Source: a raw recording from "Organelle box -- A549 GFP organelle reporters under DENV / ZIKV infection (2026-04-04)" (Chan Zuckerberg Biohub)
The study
Live A549 human lung adenocarcinoma cells, each well carrying one GFP-tagged organelle marker, were imaged in 3D every 6 hours on a spinning-disk confocal under three conditions: uninfected, Dengue-virus-infected and Zika-virus-infected. For this marker there is one well per condition, with nine fields each.

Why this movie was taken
It is one uninfected control field (well D4), for comparison with the infected wells. Left: GFP-tagged PEX3, a marker for peroxisomes, as a maximum projection that may not span the cells' whole depth, shown with gamma 0.7 and fixed contrast; the brightest parts can saturate. Right: label-free phase of the same field, one plane, reconstructed from brightfield. There is no separate nuclear, membrane or infection channel. Scale 0.352 µm per pixel. There are only five frames, at 0, 6, 12, 18 and 24 h after the first frame, so cells can move, divide or detach unseen between them. Bleaching, drift and focus were not corrected. Fields of one well may overlap and are not independent replicates. The field was not chosen for what it shows and may be uneventful.

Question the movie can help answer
In uninfected cells, how do the number and shape of the cells, and the brightness and arrangement of the PEX3 signal, compare from frame to frame over 24 h, if they differ at all?

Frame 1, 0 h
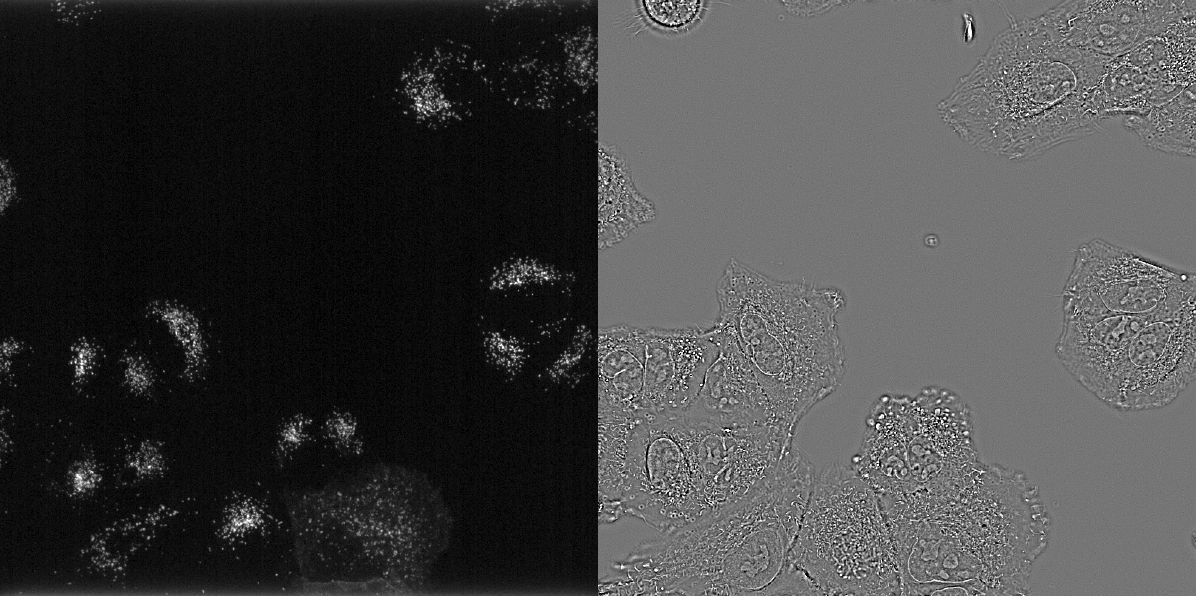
These A549 cells are epithelial-like lung carcinoma cells growing as spread, flat islands with bare substrate between them, so there is room to migrate and divide. Each carries GFP-tagged PEX3, a peroxisomal membrane protein that docks the chaperone PEX19 so that new membrane proteins can be inserted. Peroxisomes oxidise very-long-chain fatty acids, break down hydrogen peroxide and, in other work, serve as platforms for antiviral MAVS signalling; flaviviruses have been reported to reduce their number (PMC8874546). This uninfected field shows how much they vary without virus.

At the start, PEX3 marks many discrete puncta per cell, as expected for separate peroxisomes. They gather beside the nucleus in compact clusters or in crescents that curve around it, leaving the nucleus and much of the thin periphery sparse. Microtubule-based transport probably maintains this placement. One large, spread cell at the lower edge differs: its puncta are scattered over a diffuse haze that reaches the cell margin, and a neighbour just showing beneath it is at least as hazy. Perhaps some PEX3-GFP is off peroxisomes in these cells, though autofluorescence could contribute.

Most cells are flat with clear nuclei and nucleoli. One rounded cell with fine projections could be entering division or detaching, and a small cell cluster with a beaded edge has two neighbouring peroxisome groups, possibly recent daughters.

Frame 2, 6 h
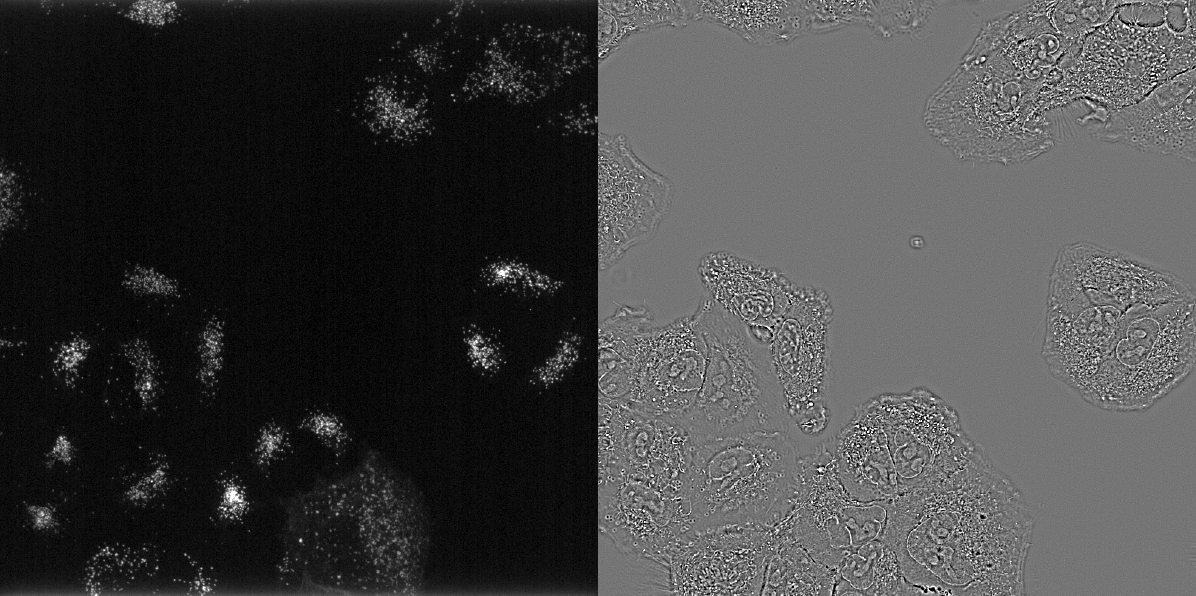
Several cells probably divided in this gap. The large cell capping the left-hand island, which had a single peroxisome crescent, is replaced by two smaller cells with beaded margins, each with its own elongated PEX3 group; together these carry roughly four-fifths of the original PEX3 signal. Mitosis itself was missed, so a neighbour moving in is possible, but sharing the mother's peroxisomes between daughters fits best. In the lower left-hand island, one cluster likewise gives way to two smaller ones of similar combined signal. In the upper island, the crescent-bearing border cell's single large nucleus is replaced by two small nuclei, but PEX3 there is split about five to one. That is either an uneven division or a small neighbour, since other mammalian cells share peroxisomes equally (PMC2633614). New peroxisomes would later restore numbers by growth and fission, known from other work.

The earlier beaded pair has now flattened, with a smoother edge and two peroxisome groups still apart, supporting the guess that they were recent daughters respreading. The rounded cell is gone and flat cells occupy that border; whether it divided, respread or left is unresolved.

Peroxisomes remain discrete and mostly juxtanuclear, but clusters reshape: one in the three-cell island has tightened to a bright focus. The hazy cell keeps its haze, with puncta now denser on one side of its nucleus, and its hazy neighbour still shows beneath it.

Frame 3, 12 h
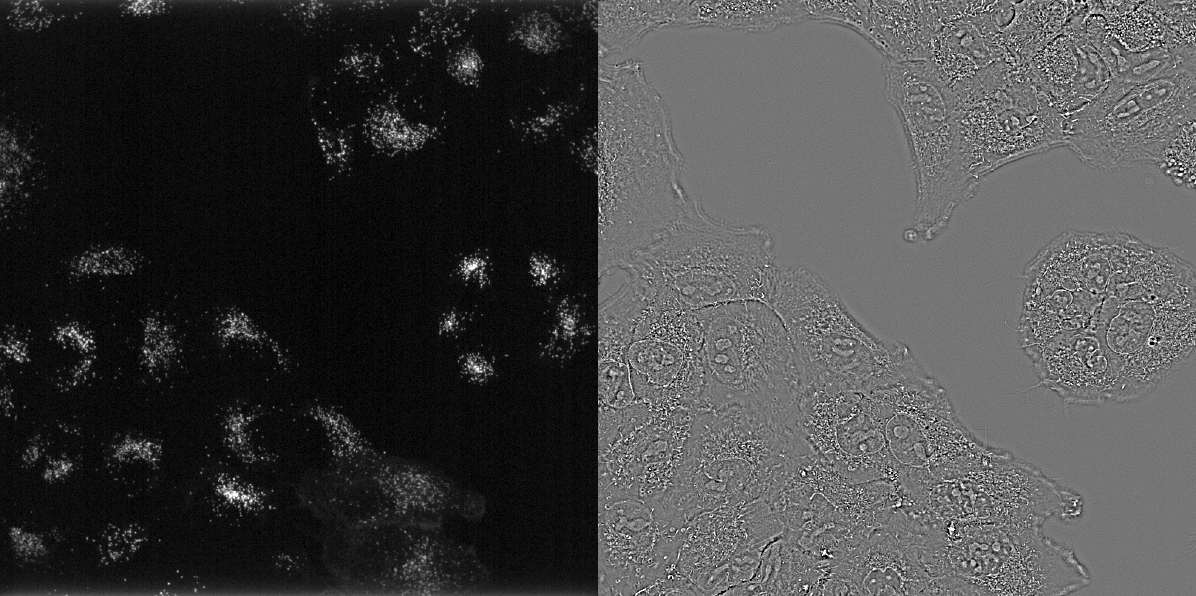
Division probably continued through this gap. The three-cell island now holds about five peroxisome groups, several small and compact, within a rounder outline. Four small nuclei have taken the place of two, while one large nucleus remains, so two of its cells probably divided; mitosis was again missed.

Two adjoining hazy cells with ruffled, protruding free edges now occupy the place of the large hazy cell, each with its own peroxisome group. Their nuclei are smaller than its single large one, which fits a division that passed peroxisomes and diffuse signal to two daughters. However, a second hazy cell was already visible beneath it at 0 and 6 h, so one of the pair could be that neighbour moving into view. The haze could still be off-peroxisome PEX3-GFP or autofluorescence, and whether it is inherited is open.

The two beaded cells above the left-hand island have flattened and joined the sheet, supporting recent division followed by respreading. The sheet has also met the cell at the left edge, closing that gap. In the upper island, a cell at the free border extends a thin, tapered process over the bare substrate toward the other cells, probably part of its migration; whether it leads or trails cannot be told from one frame.

As cells spread, several PEX3 clusters open into nucleus-hugging crescents. Puncta stay discrete, with no obvious general loss.

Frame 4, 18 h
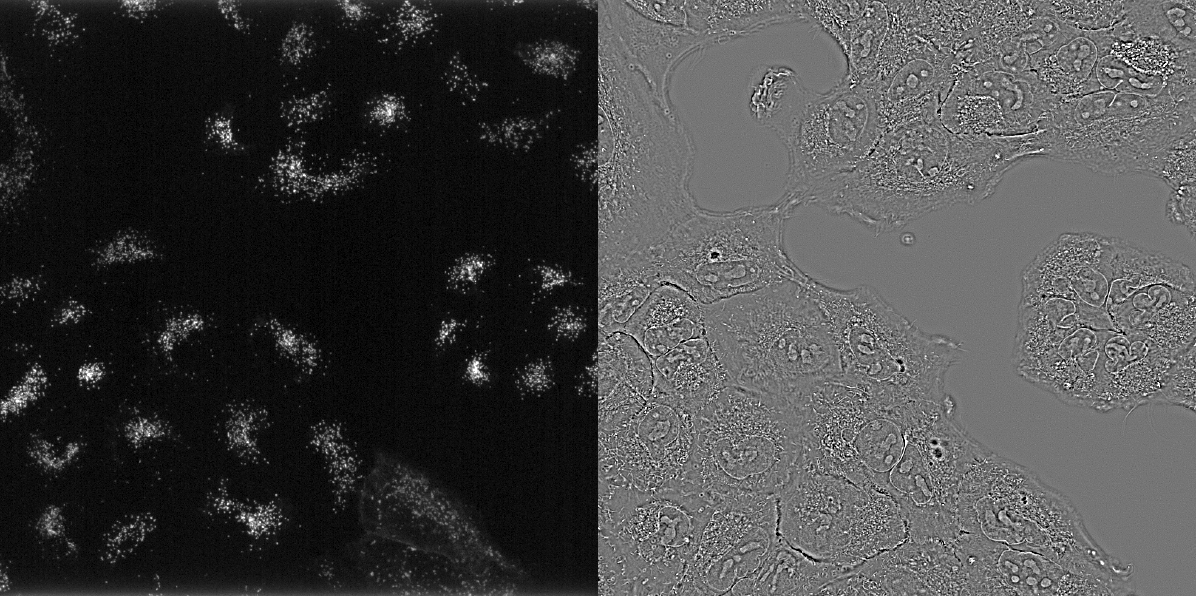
The upper island has migrated as a group towards the left-hand sheet: its border cell, broad crescent and compact bright cluster all shift the same way by roughly 25 to 40 µm in 6 h, while most of the sheet's peroxisome groups move 10 µm or less and the separate right-hand island about 1 µm, ruling out stage drift as the cause. A thin extension now bridges the two groups in place of the tapered process, which has retracted or swung across to the sheet. It encloses a bare pocket into which the border cell appears to push a ruffled protrusion.

Division probably continues too. One crescent-bearing cell in the sheet is replaced by two small neighbours, each with a compact PEX3 group. The former three-cell island now has about six groups, its last large nucleus having given way to smaller ones, as if each original cell had divided once; mitosis was again missed.

The hazy pair has mostly lost its ruffled edges. Haze outlines one elongated cell along the free border, and a second hazy cell lies beneath it, partly out of the field. The large cell at the left edge looks blurred only where its peroxisomes crowd around the nucleus; its thin periphery is almost as dark as bare substrate, so it does not share the cell-wide haze.

Peroxisomes elsewhere stay punctate and juxtanuclear, so their layout persists through crowding and movement.

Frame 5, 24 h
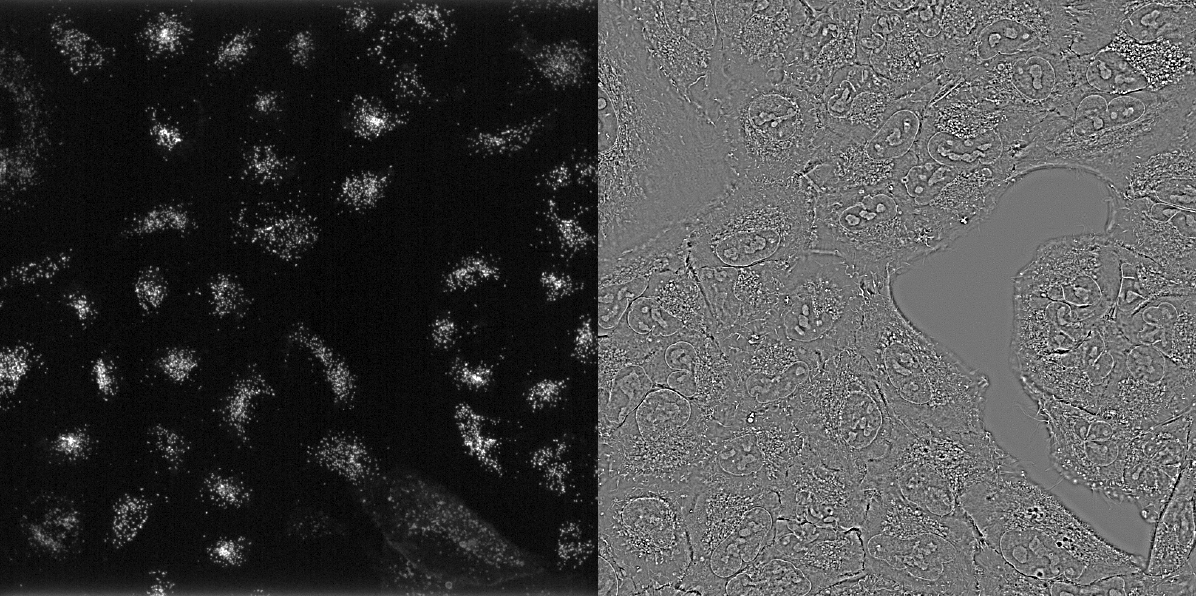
The islands have merged into a nearly continuous sheet through migration, spreading and probably division, and cells now cover about nine-tenths of the field. The bare pocket between the upper island and the left-hand sheet has closed, and the upper cells have moved further toward that sheet. The right-hand island now meets the upper cells and has gained neighbours below, some probably arriving from outside the field. The upper island and left-hand sheet border the remaining gap with smooth, concave margins, perhaps held under actomyosin tension, whereas the right-hand island bulges into it and its new lower neighbours have beaded edges with fine projections.

In the left-hand sheet, one crescent has given way to several rounder PEX3 groups in the same area. Division fits, but cells have rearranged too much to identify daughters. One broad, loose group in the former border region contrasts with compact groups nearby, so packing still varies between cells.

The elongated cell keeps its haze, and some haze still shows beneath it at the field edge. Across 24 h, PEX3 groups become more numerous as cells fill the field, yet puncta stay discrete and mostly juxtanuclear, and the PEX3 signal per area of cell ends close to where it began. In this field uninfected cells therefore maintain their peroxisomes through growth, but cluster shape alone would be a weak sign of infection.

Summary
These A549 cells divide, migrate and join into an epithelial sheet while keeping their peroxisomes as separate, mostly juxtanuclear organelles. At 0 h, flat islands were separated by bare substrate, and PEX3 puncta formed clusters or crescents beside nuclei. By 6 h, one large cell capping the left-hand island had given way to two smaller cells that together carried roughly four-fifths of its PEX3 signal, and similar replacements had probably begun elsewhere. The three-cell island held about five PEX3 groups by 12 h and about six by 18 h, with smaller nuclei replacing its large ones. Division best explains these changes, though no mitosis was caught. The upper island moved roughly 25 to 40 µm toward the left-hand sheet between 12 and 18 h, bridged to it by 18 h and closed the pocket between them by 24 h, leaving one gap. Microtubules and motors probably hold peroxisomes near the nucleus. Inheritance by daughters, followed by growth and fission known from other work, would maintain their supply as cells multiply.

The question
Partly answered. PEX3 groups roughly doubled, from about 20 to more than 40 across the field, as cell cover rose from about half to nine-tenths of the substrate (compare 0 and 24 h). Entry from outside contributes, so this is not a division rate. Isolated, spread or beaded cells became smaller, more closely packed sheet cells, most clearly between 6 and 18 h. PEX3 stayed punctate and mostly juxtanuclear in every frame, while individual groups changed between compact foci, crescents and loose patches. PEX3 signal and detected puncta per area of cell stayed within about 15% of their 0 h values, dipping at 12 h and recovering by 24 h. That argues against general loss here, but projection depth, focus and bleaching limit the comparison, and of two other fields in this well, one ended about a third dimmer by the same measure and the other slightly brighter. Peroxisomes per cell were not counted. One field cannot represent the well, nor show what infection changes.

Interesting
1. Diffuse haze fills whole cells at the lower edge: two are hazy at 0, 6, 12 and 18 h, and haze persists there at 24 h, while most cells show none. One hazy pair at 12 h may be daughters, but a hazy neighbour was present from the start. It could mean excess PEX3-GFP, failed peroxisomal import or autofluorescence. The difference is clear, its cause unknown. Untagged controls, a second emission channel and co-staining for PEX14 and catalase would separate these.

2. In the right-hand island, PEX3 groups lie on the outer side of nuclei, away from neighbours (0–18 h): groups sit roughly 15–24 µm from the island's centre, nuclei 7–17 µm. Peroxisomes may follow a centrosome oriented by cell contacts, or simply take the space left by nuclei packed in the middle. Confidence in the cause is low, because boundaries are inferred from phase. Nuclear, centrosome and E-cadherin labels, with nocodazole treatment, would test this.

3. That island grew from three to about six PEX3 groups by 18 h while keeping a rounded outline and moving only about 1 µm between 12 and 18 h, whereas the upper island migrated and bridged. Adhesion or contractility may differ between islands. The contrast is visible, but its cause is speculative. Tracking every 10 minutes, with E-cadherin and myosin reporters and ROCK inhibition, would test it.

